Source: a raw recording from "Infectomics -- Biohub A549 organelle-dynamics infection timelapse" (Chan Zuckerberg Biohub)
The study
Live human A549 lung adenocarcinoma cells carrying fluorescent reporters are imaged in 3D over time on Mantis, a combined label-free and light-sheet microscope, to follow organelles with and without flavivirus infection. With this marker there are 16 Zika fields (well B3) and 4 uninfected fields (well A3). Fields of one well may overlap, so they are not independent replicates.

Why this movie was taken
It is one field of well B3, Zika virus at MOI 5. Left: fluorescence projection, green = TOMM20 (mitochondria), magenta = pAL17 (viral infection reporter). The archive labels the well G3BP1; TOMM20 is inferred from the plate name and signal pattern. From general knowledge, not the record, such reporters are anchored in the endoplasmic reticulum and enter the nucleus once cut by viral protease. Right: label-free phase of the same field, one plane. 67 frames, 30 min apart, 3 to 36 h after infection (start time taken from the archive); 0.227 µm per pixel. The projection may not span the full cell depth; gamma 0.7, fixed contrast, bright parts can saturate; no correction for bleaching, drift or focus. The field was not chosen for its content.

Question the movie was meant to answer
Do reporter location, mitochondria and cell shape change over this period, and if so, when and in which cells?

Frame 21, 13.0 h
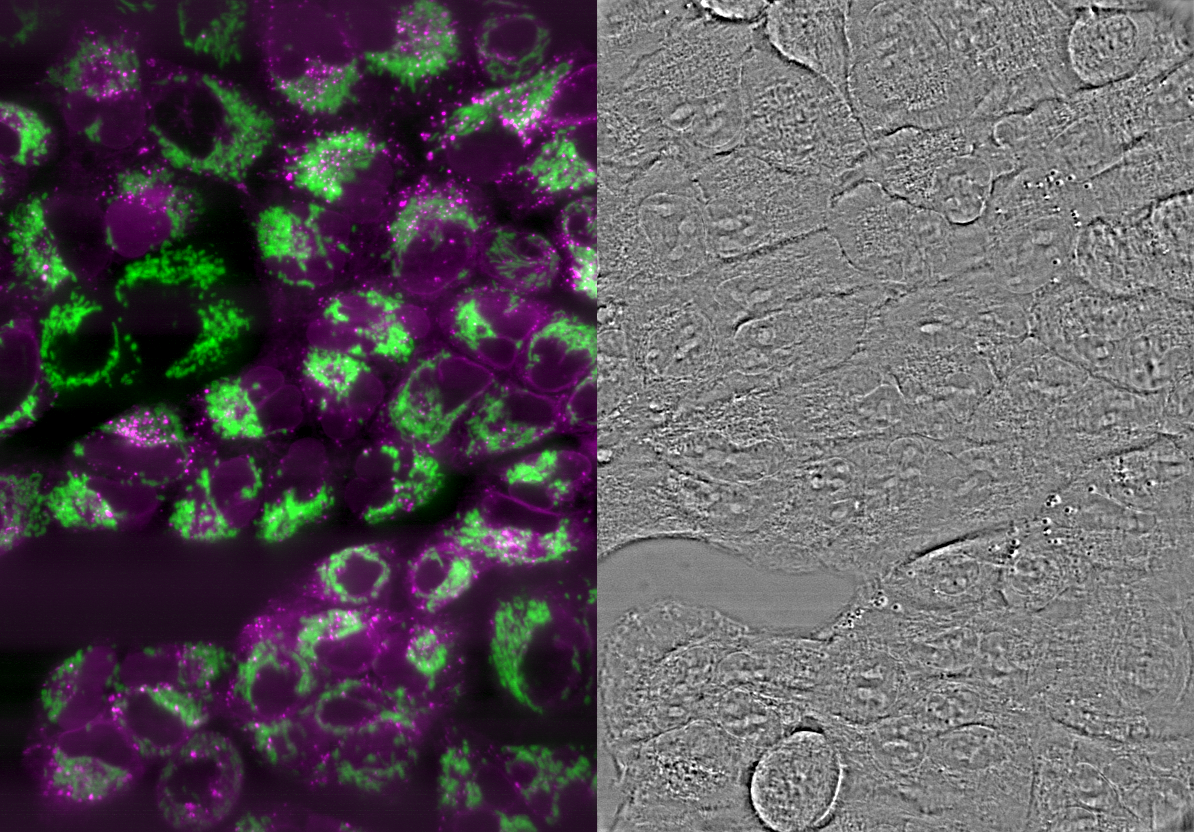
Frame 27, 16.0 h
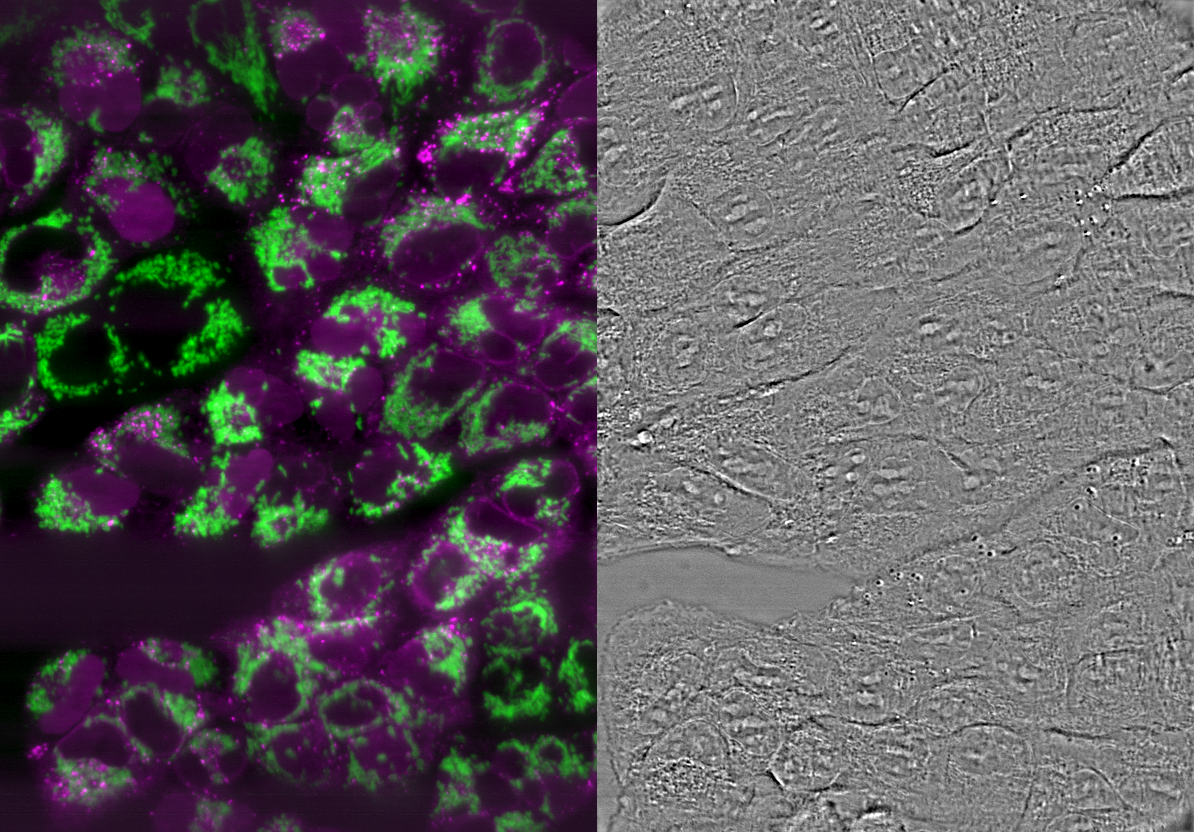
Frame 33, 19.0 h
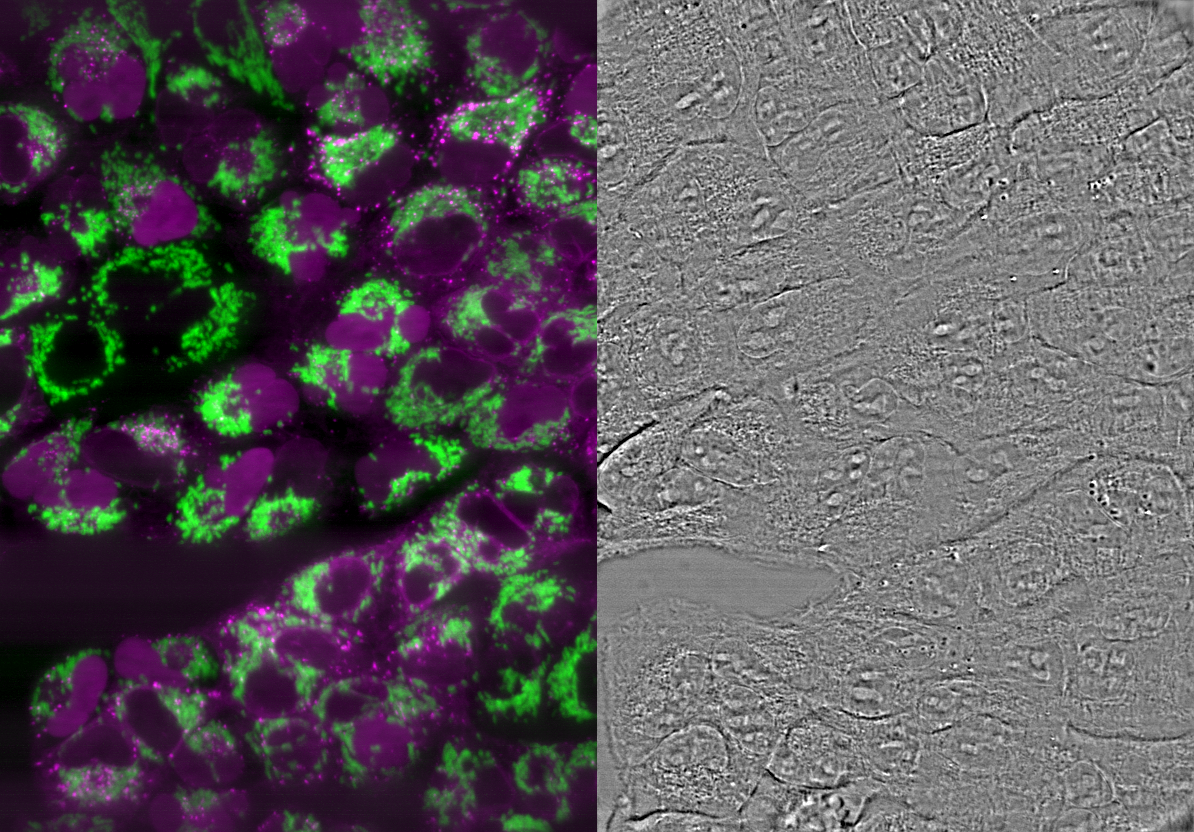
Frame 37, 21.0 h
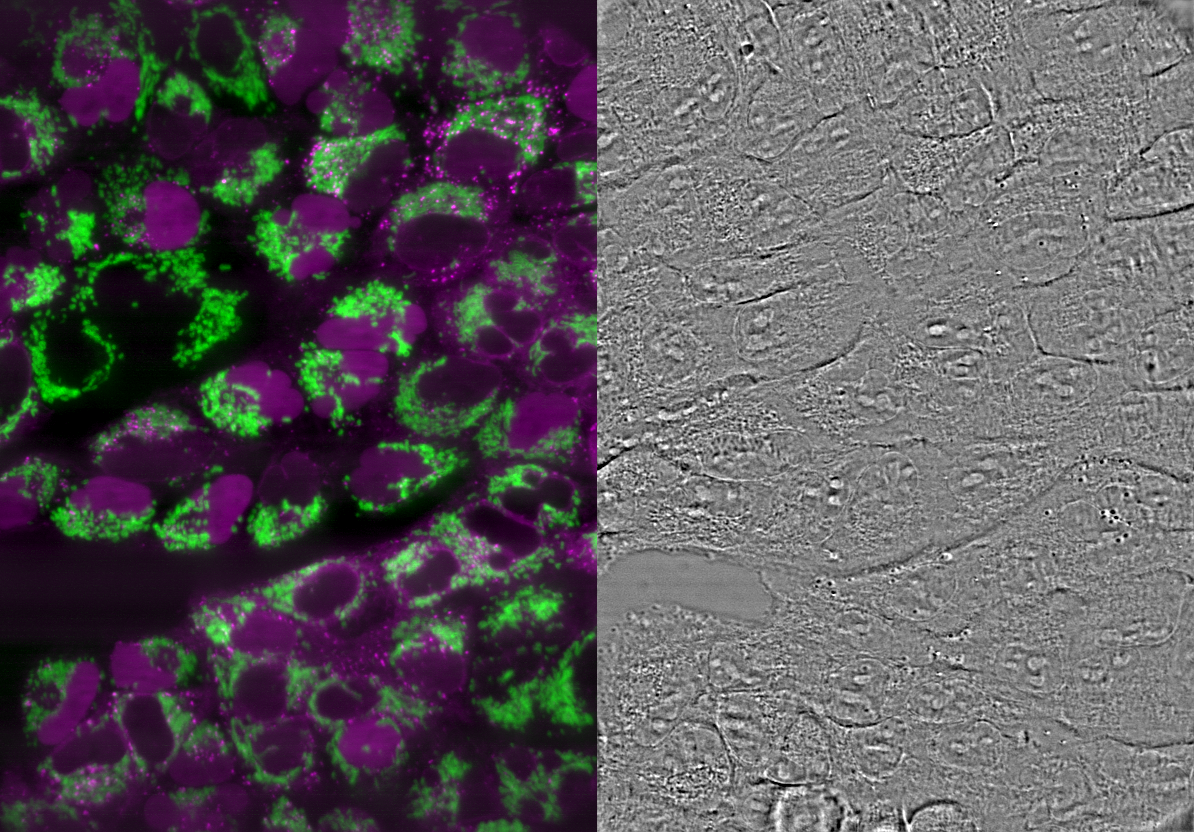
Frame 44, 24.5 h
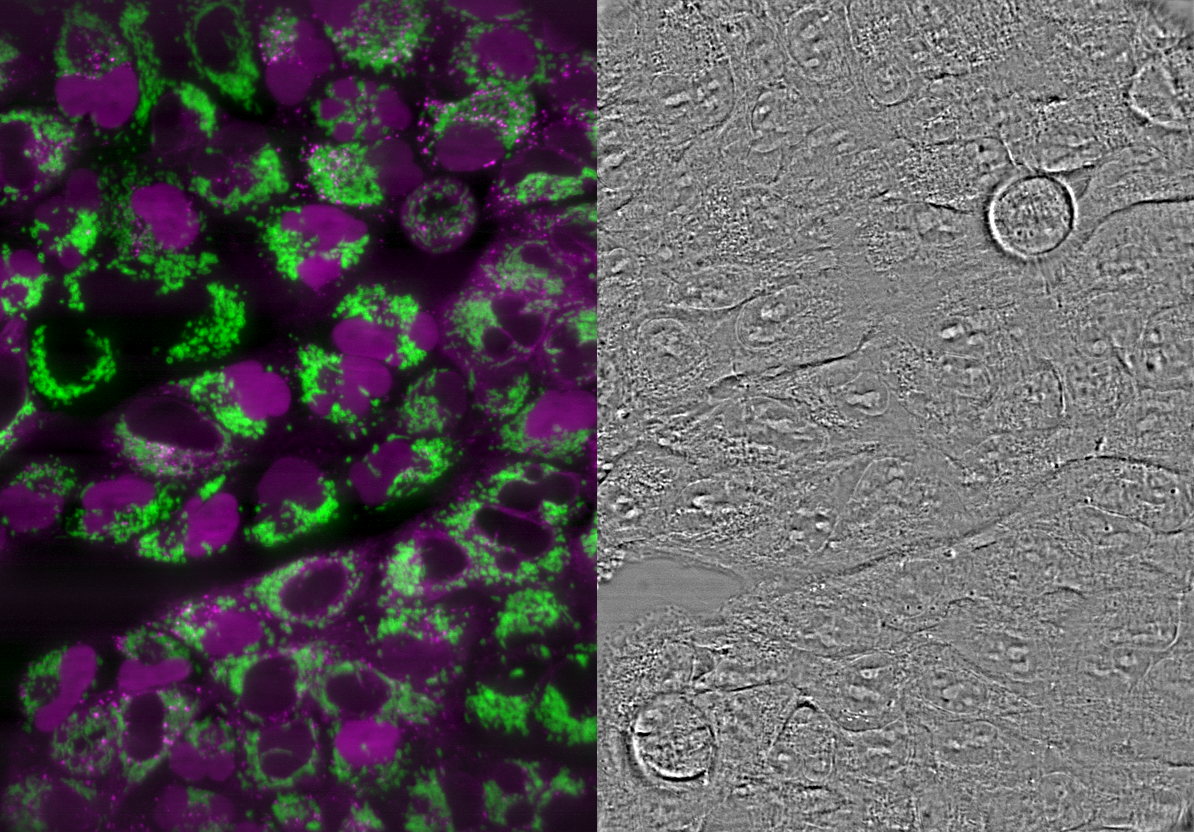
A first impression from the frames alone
The mitochondrial pole moves around the nucleus of an unswitched cell but stays in the nuclear cleft of switched neighbours. Seen: this cell carries its mitochondria and pAL17 puncta above the nucleus to about 21 h, on the left at 22.5 h, below at 24.5 h, at the lower right from about 27.5 to 32 h, and back on the left by 35 to 36 h. The adjacent switched cells keep their mitochondria at the same indentation for many hours. Known: centrosome, Golgi and mitochondria can move together, and Zika virus can gather ER around that centre. Inference: the late viral compartment may lock the cell centre into the nuclear cleft, so mobility of the mitochondrial pole could mark infection state as well as nuclear shape does. One mobile cell is not enough to show this, and cell migration or nuclear rotation could explain it.

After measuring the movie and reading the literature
Mitochondrial cap swings around nucleus, switched or not
In one cell whose infection reporter has not switched, the cluster of mitochondria swings around the nucleus, but 3 of 4 tracked switched neighbours also swung theirs by more than 110 degrees within 8 hours, and uninfected cells included both moving and still clusters, so in these few cells the motion does not tell infection state.

The first reader proposed that mitochondria travel around the nucleus of an unswitched cell but are held in a nuclear cleft in switched neighbours. The decisive test, angular motion aligned to filling in many speed-matched cells, could not be run because dim nuclei do not segment. What follows rests on 5 hand-tracked cells here, 7 uninfected cells and automatic tracks of filled nuclei.

The moving cell is real. Cell D carries its mitochondria and reporter puncta from above the nucleus, past its left side, to below and lower right, and back to the left by 35-36 h. Its pole angle spans 295 degrees (268-314 with seed jitter), and it never switches. At frames 38-43 nucleus and cap exchange places while the nucleus is pinched into an hourglass, also visible as one outline in single-plane phase. Drift is shared by nucleus and cap, and the cap stays beside the nucleus, so projection is an unlikely cause.

The contrast fails. Of 4 tracked neighbours, 3 turned by more than 110 degrees within 8 h: N1 and U mostly when filled, N3 partly before and partly after. N2 stayed nearly still. N1 and U turned faster after switching; N3 slowed. In 2 uninfected fields, 3 of 7 cells moved more than 90 degrees in 8 h and 4 of 7 did not. In 3 infected fields, 13 of 34 filled nuclei were scored as moving more than 90 degrees in 8 h, an upper estimate because neighbouring mitochondria intrude.

Evidence the other way must be stated. D is the fastest cell of all, 23 degrees per hour against 5-15 in switched neighbours and 2-19 in uninfected cells, and its cap also travels fastest. In field 001000, 9 of 12 filled cells stay under 90 degrees in 8 h. A modest slowing after switching is therefore not excluded; locking is.

Nuclear concavities face the cap more than shuffled data in 2 of 3 infected fields. This fits the nearest paper opened, PMC8699624, where Zika gathers ER around the centrosome beside a bean-shaped nucleus, and PMC13288479 in A549. The alignment was not measured in uninfected cells.

Seen: relative motion of nucleus and cap. Untested: its cause, the centrosome's place, and whether the nucleus itself rotates. Best explanation, inferred: ordinary nuclear repositioning in crowded, motile A549 cells, about 75%. The finding scores low.

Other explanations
1. The viral compartment locks the pole in a nuclear cleft after switching: about 4%. For: nuclear concavity faces the pole more than shuffled in 2 of 3 infected fields (median gap 42 deg against 84; 17 against 86), not in the third (48 against 57, 4 cells); N2 still; N3 slows. Against: N1 and U turn 122-171 deg in 8 h while mostly filled. Cleft and pole may turn together; not tested in controls.
2. A weaker average slowing after switching: about 14%. For: D is the fastest cell; 9 of 12 filled cells in field 001000 stay under 90 deg in 8 h; N3 slows. Against: N1 and U speed up; 4 of 7 uninfected cells are as still. D is one unswitched infected cell, and N is too small to exclude this.
3. Two overlapping cells or mistaken identity at frames 38-43: about 5%. For: two lobes of different brightness. Against: one phase outline, continuous cap, single oval by frame 44.
4. Drift, focus, bleaching or the projection: about 2%. Drift is under about 20 px in all and is shared by nucleus and cap, while neighbouring cells turn at different times. A projection could hide movement over or under a nucleus and could make apparent lobes, but D's cap stays beside the nucleus (offset at least 24 px) and the single-plane phase shows the same hourglass.

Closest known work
Nearest, opened in passages: PMC8699624, Zika in SNB19 cells. Same: a compartment beside the nucleus around the centrosome, with a bean-shaped nucleus. Differs: no pole angle over time and no switching reporter in the passages read. It cites cytomegalovirus work in which the Golgi microtubule centre regulates nuclear rotation.
PMC13288479 (opened in passages): A549; West Nile and Zika vesicles cluster on one side of the nucleus, and mitochondria condense there in West Nile infection. Same cell line; fixed-cell mitochondrial images, no angular motion.
PMC10754076 (opened in passages): live imaging of Zika compartments converging beside the nucleus; no pole rotation seen in the passages.
PMC9640912 (abstract only): protease-cleaved ER-to-nucleus reporter for dengue.
PMC9179490 (abstract only): centrosome relative to nucleus in migrating Dictyostelium.
Left as new: only the single-cell description of the cap swing and the nuclear pinching in D. I did not open a paper on nuclear rotation in uninfected human cells; that it is ordinary rests on general knowledge and on the uninfected movies.

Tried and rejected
Automatic segmentation of unswitched nuclei failed, so D, the neighbours and controls used hand seeds. The automatic tracker for filled nuclei agreed with hand tracks for N1 (219 against 225 deg) and U (88 against 109), but not N2 (256 against 45; partly different time spans, split cap, intruding neighbours), so its counts are upper estimates.
My first draft said N1, N3 and U were all stillest before filling. The added test did not bear this out: N3 moved 37 deg over frames 18-26 and slowed after switching; only N1 and U sped up. U's ratio at frame 56 is probably contaminated by D.
Searches for nuclear rotation in uninfected cells and for the cytomegalovirus rotation paper gave no direct hit.

